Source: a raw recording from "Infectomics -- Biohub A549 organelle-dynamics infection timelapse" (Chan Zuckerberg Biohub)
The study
Live A549 human lung adenocarcinoma cells carrying fluorescent reporters were filmed in 3D over time on Mantis, a combined label-free and light-sheet microscope, in three conditions: uninfected (well B2), dengue virus at MOI 5 (B3) and Zika virus at MOI 5 (B4), 81 fields each.

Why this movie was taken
It is one of the many uninfected control fields from well B2 (no virus or vehicle added), a baseline for the infected wells. Left panel: fluorescence, green = CAAX-mScarlet (plasma membrane), magenta = H2B-IFP (nucleus). Right panel: label-free phase of the same field, one plane. No channel reports infection. 11 frames, 120 min apart, from 5 h to 25 h after the other wells were infected (taking the archive's 'hours post perturbation' as the first frame); 0.260 µm per pixel. Fluorescence is a projection that may not span the cells' whole depth, shown with gamma 0.7 and fixed contrast, so the brightest parts can saturate. Bleaching, drift and focus are uncorrected. Fields of one well can overlap, so they are not independent replicates. The field was not chosen for what it shows and may be uneventful.

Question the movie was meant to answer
How do the membranes, nuclei and overall appearance of uninfected A549 cells behave over these 20 h, for comparison with the infected wells?

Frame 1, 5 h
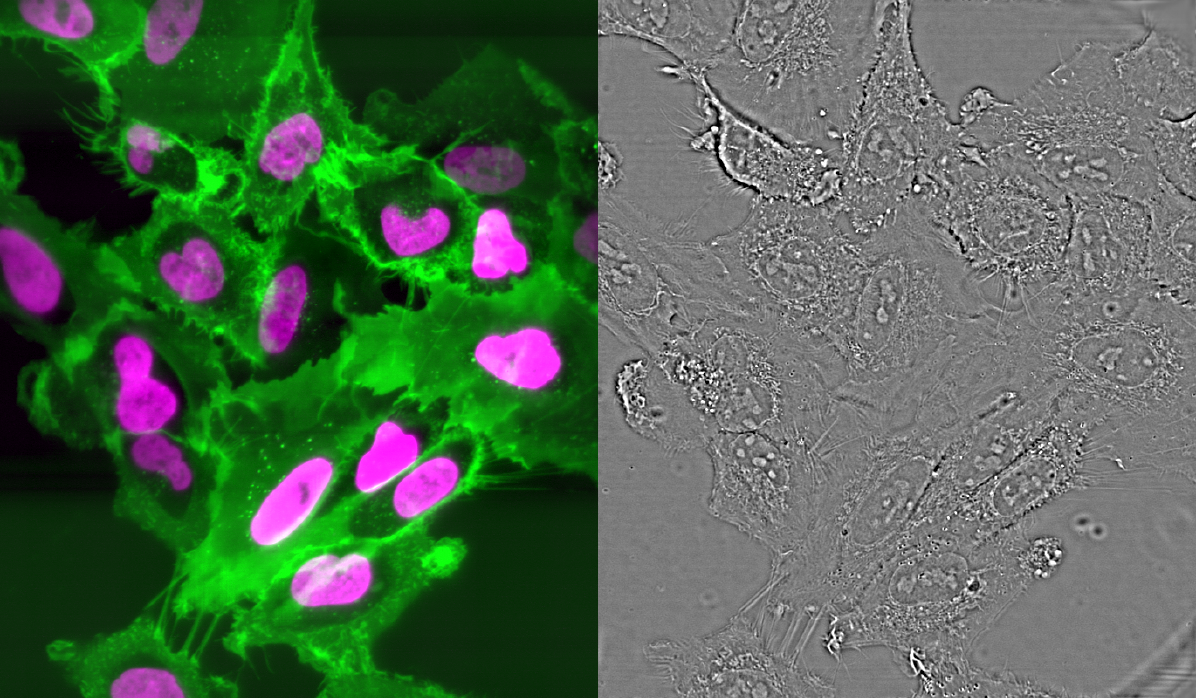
These are A549 cells, an epithelial lung adenocarcinoma line that carries oncogenic KRAS, growing here as a loose, incomplete sheet without virus. CAAX-mScarlet carries a lipid anchor that holds it mainly on the inner face of the plasma membrane, so it reports cell edges, protrusions and some internal membranes. H2B-IFP is built into chromatin and reports nuclear shape and mitosis. Phase contrast comes from differences in dry mass, which reveal nucleoli and organelles. The movie sets the baseline for growth, movement and spontaneous death against which dengue and Zika effects can be judged. A549 cells typically double in about a day, so many could divide within 20 h, though 2 h sampling will miss many mitoses.

At 5 h the cells are attached, well spread and apparently all in interphase: no nucleus shows condensed mitotic chromosomes, and nucleoli are prominent. Granules, probably mitochondria, lipid droplets and vesicles, crowd around the nuclei. Ruffled sheets overlap neighbours, while fine filopodia or retraction fibres cross the gaps, suggesting active, motile edges. CAAX puncta near nuclei are probably endosomes. Several nuclei are indented or lobed, as is common in cancer lines, and H2B brightness varies, probably mostly through reporter expression. One small upper-left cell, with a compact, uneven nucleus and a thick phase edge, may be stressed.

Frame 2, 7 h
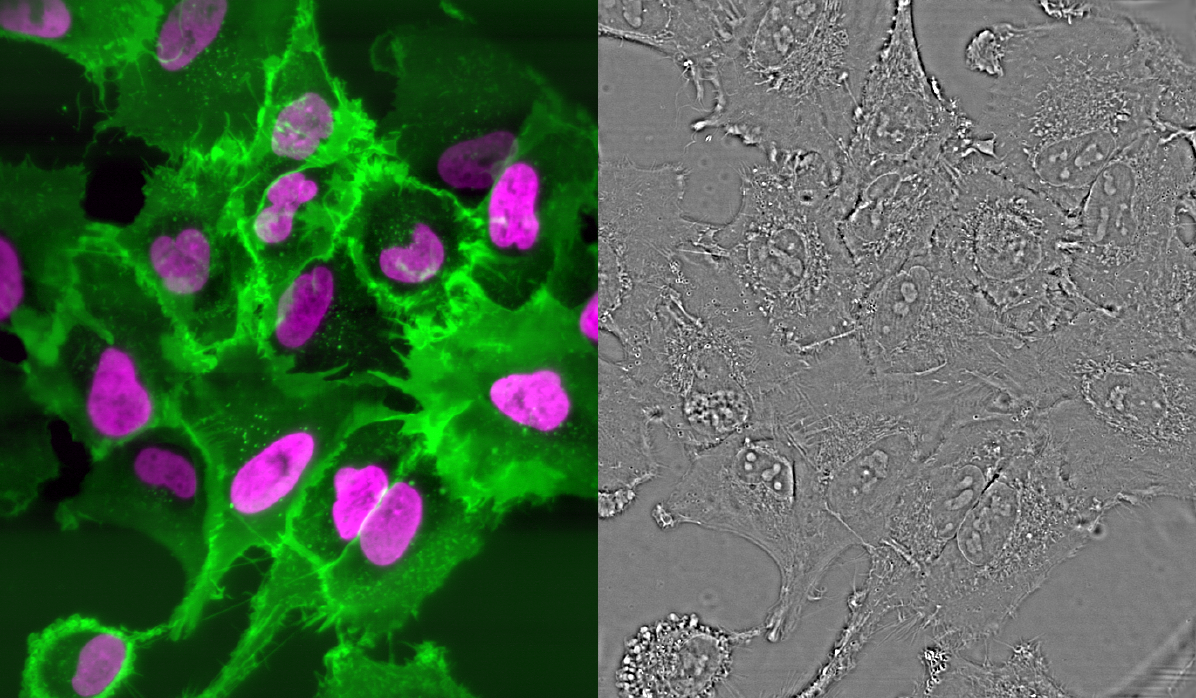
The sheet is rearranging through crawling and changing contacts, with no condensed mitotic chromosomes visible. The small upper-left cell has left its position, and a similarly lobed nucleus now lies among the central cells. If it is the same cell, it crawled about 40 µm without its thick edge, so that edge probably reflected motility or incomplete spreading rather than stress.

The bright-nucleus cell on the right has pulled back the broad lamella that overlapped its neighbours, leaving a spiky margin typical of retraction, probably driven by actomyosin and uneven adhesion release. Other sheets have spread into the upper-left gap. Two lower-central nuclei remain side by side, about 11 µm apart, with CAAX-rich membrane between them. They were already separate neighbours about 12 µm apart at 5 h, so this is a persisting contact, not a division in this interval. The kidney-shaped nucleus that lay below them is no longer there; its cell has probably crawled across the lower border.

At the lower left, a cell has contracted, with a knobbly edge and a thin tether to its neighbour. Its nucleus remains smooth and uncondensed, so detachment, early rounding or stress is possible, but death is not shown.

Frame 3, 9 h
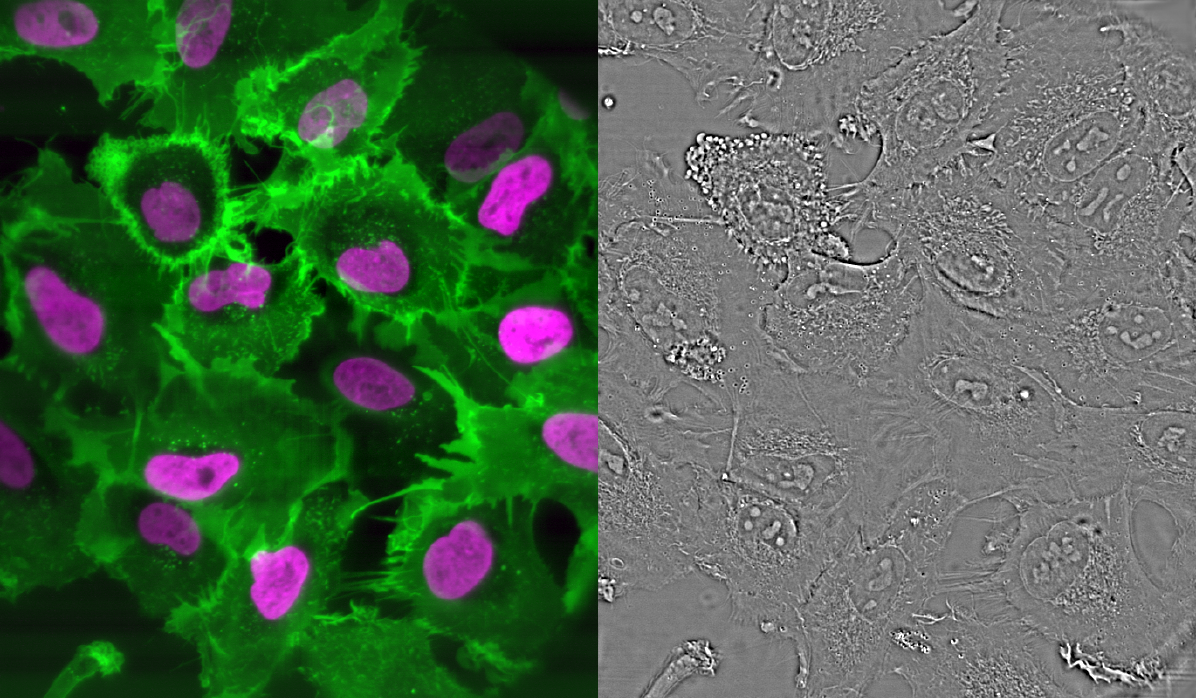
The sheet is still loose and motile, with contacts made and broken within 2 h. The two lower-central nuclei that lay side by side are now nearly 50 µm apart, with slender processes and a gap between their cells. Their contact was therefore transient, perhaps ended by contact inhibition of locomotion.

In the upper left, what is probably the cell with the heart-shaped nucleus has contracted. CAAX-rich projections crowd its margin, and its phase edge is thick and knobbly, as expected when a shrinking cell folds excess membrane into microvilli, ruffles or small blebs. Strands still link it to neighbours across a new gap. Its nucleus is uncondensed, so neither mitosis nor apoptosis is shown; motile contraction, early rounding or stress remain possible.

The lobed-nucleus cell has moved about 25 µm and spread a broad lamella, with its nucleus at the opposite side, consistent with crawling. The contracted lower-left cell is gone, leaving only a blunt process at the border; it may have left the field or detached.

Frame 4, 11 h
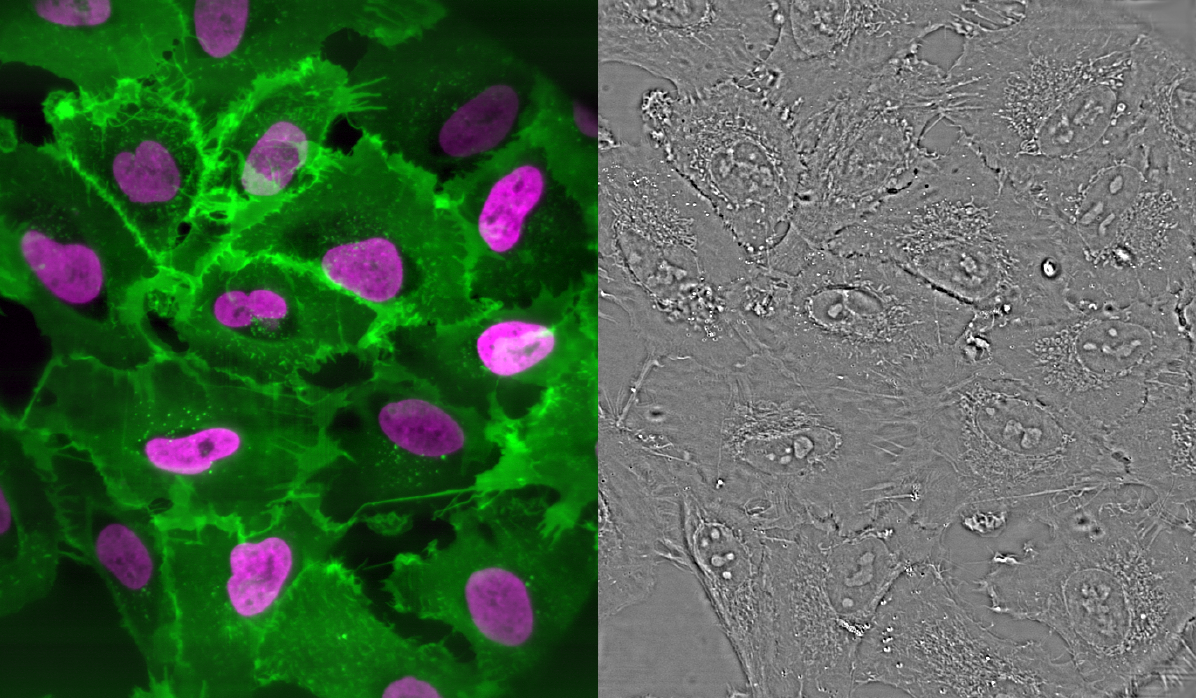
The contracted upper-left cell has respread, so its shrinkage was reversible and was neither mitotic rounding nor death. Its nucleus keeps its notch and smooth chromatin, and the knobbly phase border has flattened except at one corner. Folded membrane probably unfolded as actin-driven protrusion and new adhesions outpaced contractility. The cell now meets its neighbours along long, CAAX-rich borders, and the gap beside it has largely closed, though overlapping or ruffled edges could look just as bright as true junctions.

The lobed-nucleus cell has also widened its contacts. CAAX puncta gather at its nuclear notch, probably recycling endosomes or Golgi near the centrosome, where such organelles commonly indent the nucleus.

Below, the dimmer of two neighbouring nuclei has moved away from the brighter one, and its cell has become narrow and elongated, consistent with crawling. Smaller gaps persist elsewhere, so the sheet is still remodelling. No nucleus shows condensed mitotic or fragmented chromatin.

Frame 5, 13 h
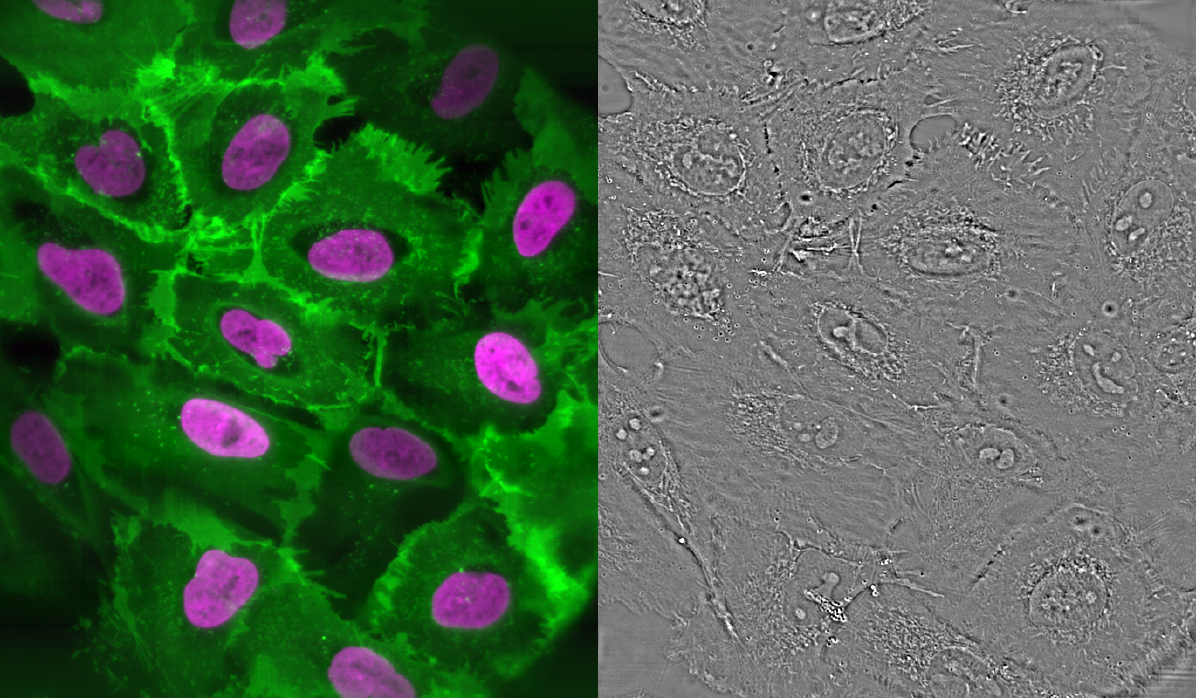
The cells are filling the sheet by spreading and crawling, not by dividing, since every nucleus still has interphase chromatin. The lobed-nucleus cell and its neighbours have covered the central gaps, and a thin, CAAX-rich ridge now marks where it meets the bright-nucleus cell. That ridge is probably two membranes pressed or folded together; CAAX alone cannot show that a cadherin junction has formed.

Nuclei are changing shape with their cells. The long, bent nucleus left of centre is now a broad oval, and the triangular one above is also more oval, probably as cytoskeletal forces and cell height shift. The lobed nucleus keeps its deep notches, suggesting a more lasting shape. CAAX puncta remain beside it, modestly supporting the endosome or Golgi reading.

The narrow cell at the lower left has moved its nucleus about 35 µm up and left, drawing out a long tail in phase. This fits polarised crawling with slow rear detachment.

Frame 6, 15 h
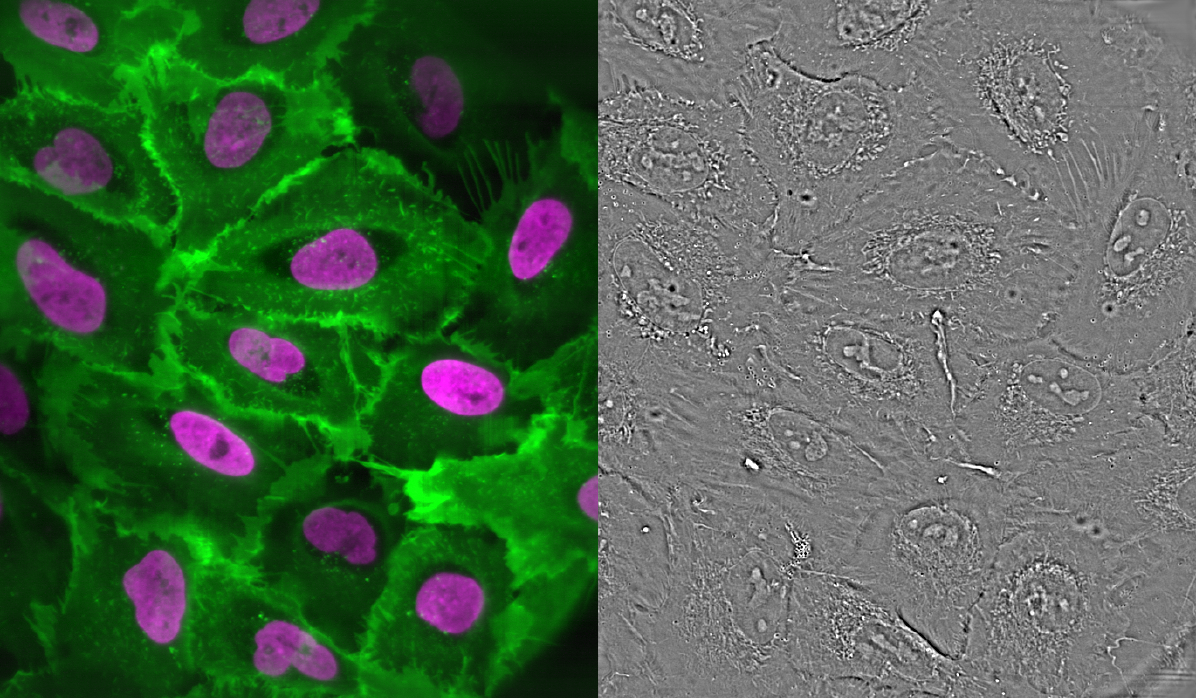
The sheet is still rearranging by crawling, and one cell's departure is coupled to its neighbour's advance. The dim-nucleus cell below centre has moved its nucleus about 25 µm down and left, while the CAAX-bright lamella to its right has spread over part of the vacated space. Its nucleus is now kidney-shaped, with CAAX puncta in the concavity, on the side it moved toward. Puncta lay on that side at 13 h too, so they may be Golgi or endosomes positioned ahead of the nucleus.

The bright-nucleus cell has shifted toward the lobed-nucleus cell. The ridge between them persists, now branched and thick in phase, as expected if opposing membranes are buckling together.

At the upper right, straight, parallel CAAX strands, also visible in phase, span a gap beside the right-hand cell; these are probably retraction fibres left on adhesions as its edge withdrew. CAAX signal crosses parts of several nuclei, probably from overlapping lamellae. Chromatin remains interphase throughout.

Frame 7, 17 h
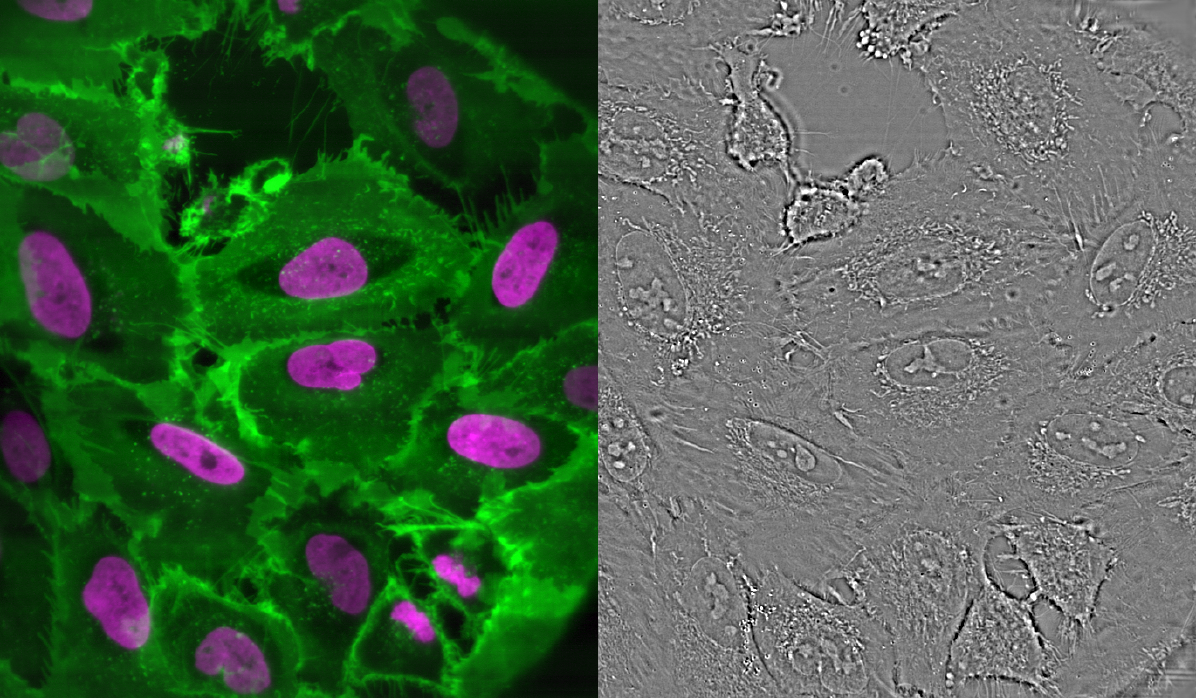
The sheet has produced its first clear division. At the lower right, the cell with the round interphase nucleus at 15 h is replaced by two small cells with compact, bright, irregular nuclei about 17 µm apart. These are probably daughters whose H2B-packed chromatin is still decondensing. They are already flattening, although gaps and CAAX-rich edges separate them, so mitosis and much of cytokinesis fell between frames.

The large cell above centre may also have divided. Its broad body has given way to two compact, knobbly bodies joined by a thin strand, with long fibres crossing the exposed gap. Their H2B is faint, perhaps because rounded cells lift chromatin above the projected depth. Apoptotic fragmentation or severe contraction is also possible; respreading with two nuclei would favour division.

The lobed-nucleus cell has moved about 18 µm toward the space vacated by the bright-nucleus cell, and their buckled ridge is gone, so that contact was transient.

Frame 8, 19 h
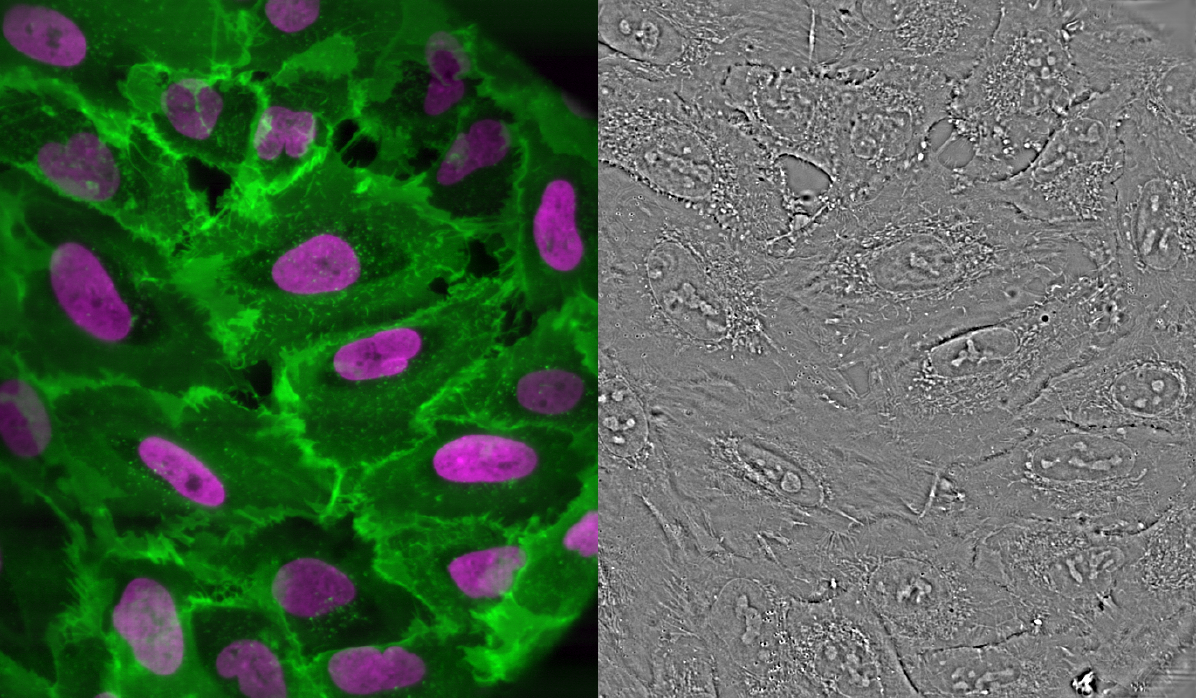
The sheet is gaining cells by division and closing its gaps as the daughters spread. The two knobbly bodies above centre have flattened into cells with separate nuclei about 25 µm apart, which strongly favours division over apoptosis or contraction. Their H2B is readily visible again, supporting the idea that rounding had lifted chromatin out of the projected depth. Each nucleus is smaller than the parent's. One is deeply notched, as can happen when an envelope reforms around a chromosome mass; the other has a smooth outline. CAAX signal marks folds over both, from membrane either within them or lying over them.

At the lower right, the daughters' nuclei have enlarged, decondensed and moved nearly 40 µm apart, with nucleolar structure visible in phase, as expected in G1.

Another division probably occurred at the upper right: two irregular nuclei with similarly dim H2B flank the former position of a single smooth one. Mitosis fits easily within 2 h, but it went unseen, so an incoming neighbour cannot be excluded.

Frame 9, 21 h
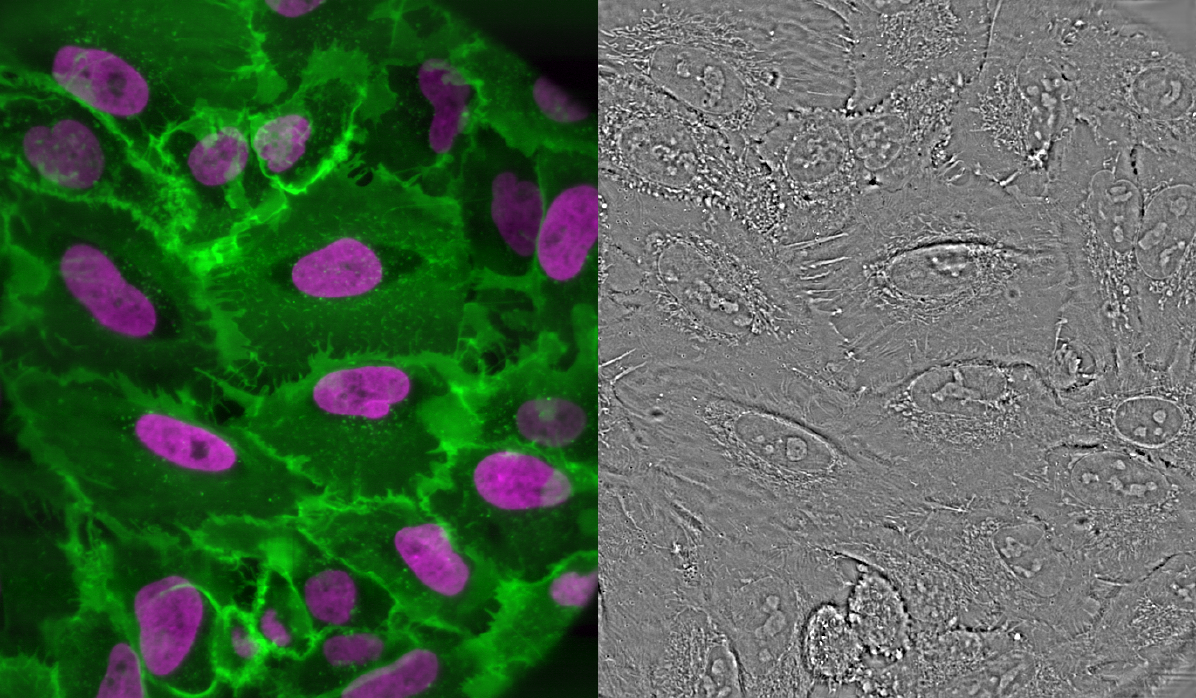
The sheet keeps adding cells while it closes its gaps. At the bottom, left of centre, two rounded, granular bodies with thick phase edges now lie side by side, each containing a compact, elongated nucleus and bounded by CAAX-rich membrane. Similar nuclear size and close pairing favour late or recent cytokinesis, probably of the dim-nucleus cell that lay below this spot at 19 h. Contraction or death is less likely, though only respreading would settle it. Just to their right, two small, equally dim nuclei occupy roughly where one larger dim nucleus was, so a second division is possible, but unseen.

The daughters above centre have closed the flanking gaps. The notched nucleus has partly rounded, as expected when a G1 nucleus expands, though its outline is still scalloped; its sister remains a smooth oval. The upper-right pair has moved apart to about 35 µm, compatible with sisters separating but not proof.

The lobed-nucleus cell has moved about 10 µm down and left, and its broad lamella now extends below its nucleus, while the bright-nucleus cell has moved a similar distance down and right.

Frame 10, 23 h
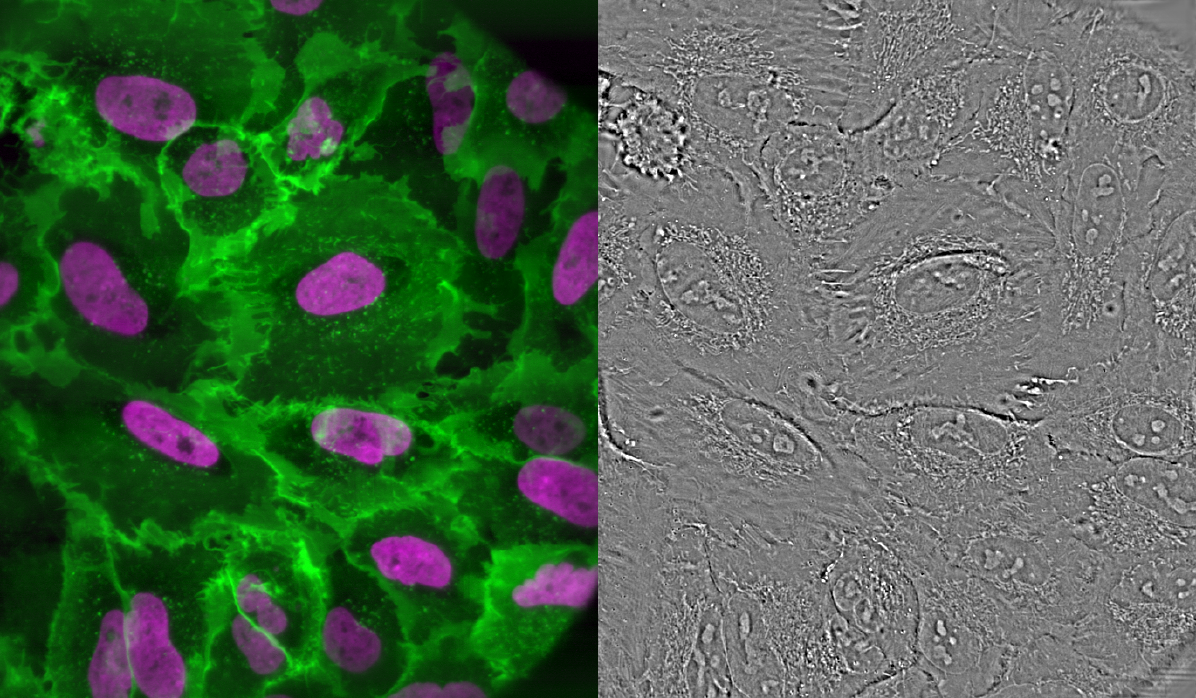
The sheet is settling its recent divisions while another cell rounds up. The two rounded cells at the bottom have flattened and their chromatin has decondensed, which favours completed mitosis over death. One holds a single elongated nucleus; in the other the chromatin lies in two touching lobes, each with its own outline in phase, so it may be bilobed or binucleate. A CAAX ridge runs mostly between the two cells' nuclei, though it overlaps one of them, so it could be a new border or a fold. Only one of the two small nuclei beside them remains identifiable, leaving that suspected division unsupported.

At the upper left, a cell with an interphase nucleus at 21 h is now a compact, knobbly body with crowded CAAX projections and barely visible H2B. The earlier dividing cell looked like this, so mitosis is likely, but contraction or apoptosis remains possible.

The daughters above centre have moved about 27 µm apart; one nucleus is smooth, but its sister is again deeply scalloped, so its irregular shape is not simply being outgrown.

The large central cell has withdrawn its right margin, leaving a folded CAAX-rich edge, strands and a gap: contraction still reopens spaces as cells are added.

